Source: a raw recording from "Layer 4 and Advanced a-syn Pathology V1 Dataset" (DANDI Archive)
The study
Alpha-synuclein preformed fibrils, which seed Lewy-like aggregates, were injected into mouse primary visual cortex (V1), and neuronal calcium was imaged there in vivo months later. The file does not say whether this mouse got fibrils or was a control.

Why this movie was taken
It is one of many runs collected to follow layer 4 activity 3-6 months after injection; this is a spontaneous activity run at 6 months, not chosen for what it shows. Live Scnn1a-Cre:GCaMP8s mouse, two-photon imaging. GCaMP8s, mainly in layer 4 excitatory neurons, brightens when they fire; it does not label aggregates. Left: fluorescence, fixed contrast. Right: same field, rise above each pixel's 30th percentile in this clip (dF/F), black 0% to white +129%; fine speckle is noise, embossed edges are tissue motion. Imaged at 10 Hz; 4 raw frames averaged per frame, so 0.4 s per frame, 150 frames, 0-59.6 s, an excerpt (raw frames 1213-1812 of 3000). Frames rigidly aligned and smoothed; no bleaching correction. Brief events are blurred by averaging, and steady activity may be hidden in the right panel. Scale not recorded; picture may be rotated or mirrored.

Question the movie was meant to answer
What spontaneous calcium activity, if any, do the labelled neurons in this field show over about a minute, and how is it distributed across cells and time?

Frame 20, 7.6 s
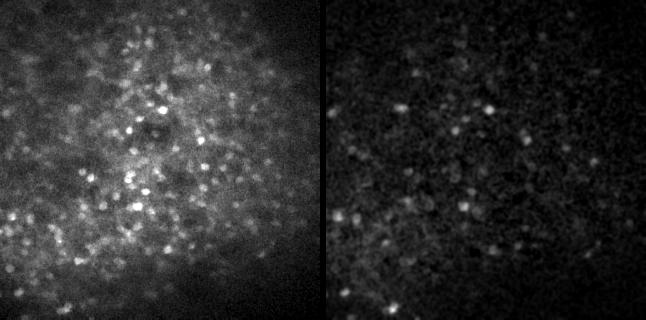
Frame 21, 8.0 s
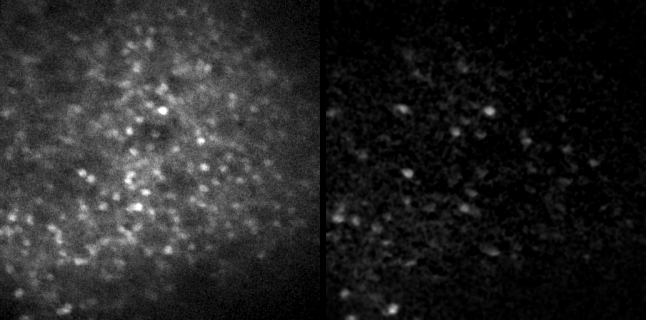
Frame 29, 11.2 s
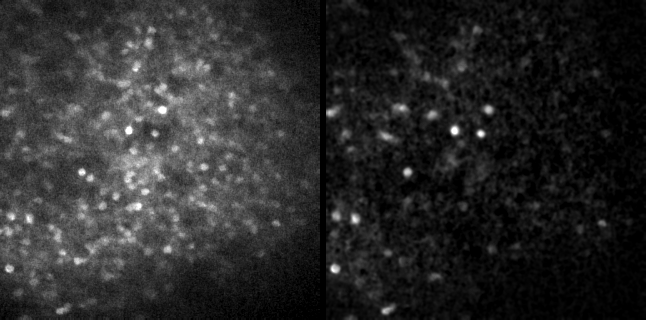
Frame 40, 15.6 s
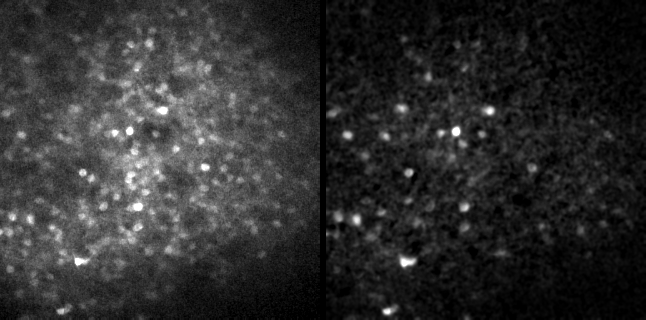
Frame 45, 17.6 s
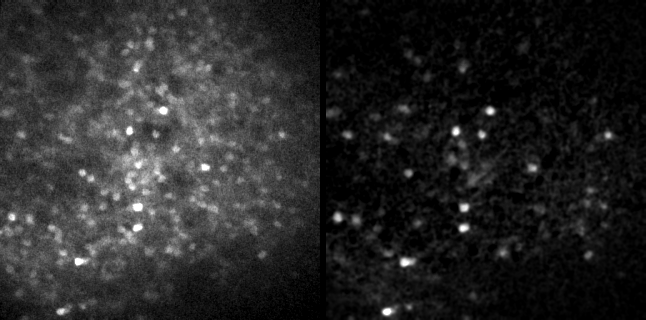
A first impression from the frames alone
Part of the 8-20 s active set returns at 55-60 s after about half a minute of other cells dominating. Seen: the gap-border cell and the upper lower-central cell, strong at about 10-20 s, are inconspicuous or much weaker through most of 24-54 s. They reappear at 56.0 s at the same positions and are among the strongest responders at 59.6 s. A left-edge cell from the early set returns too, and the small gap soma returns faintly. The return is partial: the long-active bright soma above the gap and the lower-left-edge pair do not return strongly. Inference: the final 'new' wave may be reactivation of a recurring layer 4 ensemble. Alternatively, the focal plane may have returned to its early depth, since fine texture changes near 55 s. The notes treat the closing wave as fresh recruitment, so this recurrence changes the reading.

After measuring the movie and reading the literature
Three early neurons return; no group replay shown
In a one-minute recording of a mouse's visual cortex, three neurons active early brighten again at the end, but overall the early and late active sets share only as many cells as chance would give (6 of 23).

Two tests named by the first reader could not be run: depth matching to a z-stack and recurrence over the full 3000 frames. The result below is for one minute of one field.

Layer 4 neurons here are active in bouts: the longest half-maximum bout of each active cell has a median of 6 s, and the active set turns over in blocks, with switches near 23, 43 and 55 s. The first reader saw cells of the 8-20 s set come back at the end and asked whether an ensemble had been replayed.

Of the four cells named, two return as described. The neuron on the left border of the dark gap is silent from about 34 s and jumps at 54.8 s to its earlier height; the left-edge neuron follows at 56.4 s. The upper cell of the lower-central pair rises at 55.2 s, but had been bright until about 30 s and is quiet only from about 42 s. The small soma in the gap shows no clear return.

Across the population the return is no more than coincidence predicts. Of 114 active cells, 31 were on at 8-20 s and 23 at 56-60 s; 6 were on in both, where 6.25 are expected. Removing 32 cells with clipped pixels leaves 3 of 12 against 2.93. A planted return of 12 cells was detected in 90% of trials, but one of six in only 3%. The measurements that lean the other way concern the strongest cells: 3 of 8 late cells were also strong early, 0.98 expected, p = 0.058. A stricter count of strong-silent-strong cells gives 4 of 114 against 2.0 (p = 0.13), and the 5 previously active late risers do not start more tightly together than the other 13. None of five other movies shows an excess.

A return of the focal plane is not favoured but not excluded. With somata masked, late texture matches 8-20 s (0.912) no better than 24-54 s (0.911), although better than 24-42 s alone (0.902), and quiet cells show no mean step. The spread of their changes at 54.8 s is, however, at the 98th percentile, and sharpness leans slightly towards the early value.

The closing wave is therefore best read as mostly cells not active at 8-20 s (17 of 23), with a few repeat participants; the cause is untested. Recurring spontaneous ensembles are established in layer 2/3 of mouse visual cortex (PMC8376248). This clip does not demonstrate one in layer 4, and with injection status unknown it says nothing about alpha-synuclein.

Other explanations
A. Specific small recurring group (about 3-5 cells). About 12% likely. For: the near-significant overlap of the strongest cells, r = 0.78 between two returners, 4 of 114 strict returners against 2.0. Against: triplet correlation not unusual among early-active cells (p = 0.16 at 0-22 s, 0.35 at 8-20 s, 0.09 at 0-54 s), no onset synchrony beyond other late risers, full-population overlap at chance.
B. Return of the focal plane to its 8-20 s depth. About 10%.
For or not excluded: texture step at 54.8 s is 1.19x the median step; quiet-cell step spread is at the 98th percentile (0.051, maximum 0.054); gap/ring contrast changes 0.738 to 0.758. Late texture matches 8-20 s better than 24-42 s (0.912 against 0.902), in the direction of a depth return.
Against: late texture matches 8-20 s no better than 24-54 s as a whole (0.912 against 0.911; 6 of 15 image tiles positive, mean difference -0.010, SEM 0.009), and matches 0-8, 20-24 and 42-54 s better (0.925-0.930). Quiet-cell pattern correlates -0.04 to -0.24 with the 9.6-19.2 s epochs, and +0.14 to +0.23 with the last 10 s before, though neighbouring epochs resemble each other anyway. No mean quiet-cell step (0.001). The gap-border cell dips at 57 s while the upper lower-central cell stays high. The measure has no positive control for depth.
C. Shared arousal or movement state. About 5%; no behaviour record. Block switching near 23, 43 and 55 s is compatible.
D. Noise or display artefact. Under 1%: returns of cells 1-3 are 16-28 SD at fixed positions.
COULD PROCESSING MAKE IT? Averaging 4 frames blurs events to 0.4 s but cannot make bouts of seconds. The dF/F panel was not used. The fixed contrast clips 32 of 114 cells at times, flattening peaks; the overlap result is unchanged without them. The excerpt (600 of 3000 frames) cuts the clip at 59.6 s, so the final bout is unfinished and the recurrence rate unknown. Single-plane imaging cannot separate depth from activity fully.

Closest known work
PMC8376248 (opened in passages), nearest: Long-term stability of cortical ensembles, layer 2/3 mouse visual cortex. Same: spontaneous two-photon activity, co-active groups re-identified and compared with shuffled data. Differs: layer 2/3, 5 min sessions over weeks, 2.8 stable ensembles against 0.8 in shuffles; here layer 4, one minute, no significant excess. Left as new: nothing established; only an untested possibility of a small layer 4 group.
PMC8643497 (opened in passages): striatal alpha-synuclein fibril seeding, layer 2/3 somatosensory cortex, more spontaneous activity and synchrony. Same: fibril model, two-photon imaging. Differs: area, layer, seeding site; recurrence not in the passages read.
PMC6971207 (not opened; abstract opening only): longitudinal imaging of layer 4 excitatory neurons in V1 during stimulus-selective plasticity; evoked, not spontaneous recurrence.

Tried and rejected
- Ensemble return: overlap, activity-vector similarity, shift null, 15 threshold and window settings (p 0.08-0.92), absolute thresholds (p 0.06-0.84), triplets, strict returners, onset timing; none significant, the strongest-cell versions come closest.
- Depth return: masked texture, quiet-cell patterns, gap contrast, onset timing; not favoured but not excluded. Background sharpness is slightly lower at 55-60 s (0.1226) and at 8-20 s (0.1236) than at 24-54 s (0.127-0.129), a small point for the depth return.
- 5-s window-pair scan: overlap 0.12-0.62 of expected in all six movies, partly built in by scaling each cell to its own peak; similarity at lags of 25 s or more below the shift null. Neither is used as evidence of anti-recurrence.
- Registering the other two movies of mouse 1149 by translation: r about 0.05.
- The statement that all named cells are weak over 24-54 s: false for the upper lower-central cell.

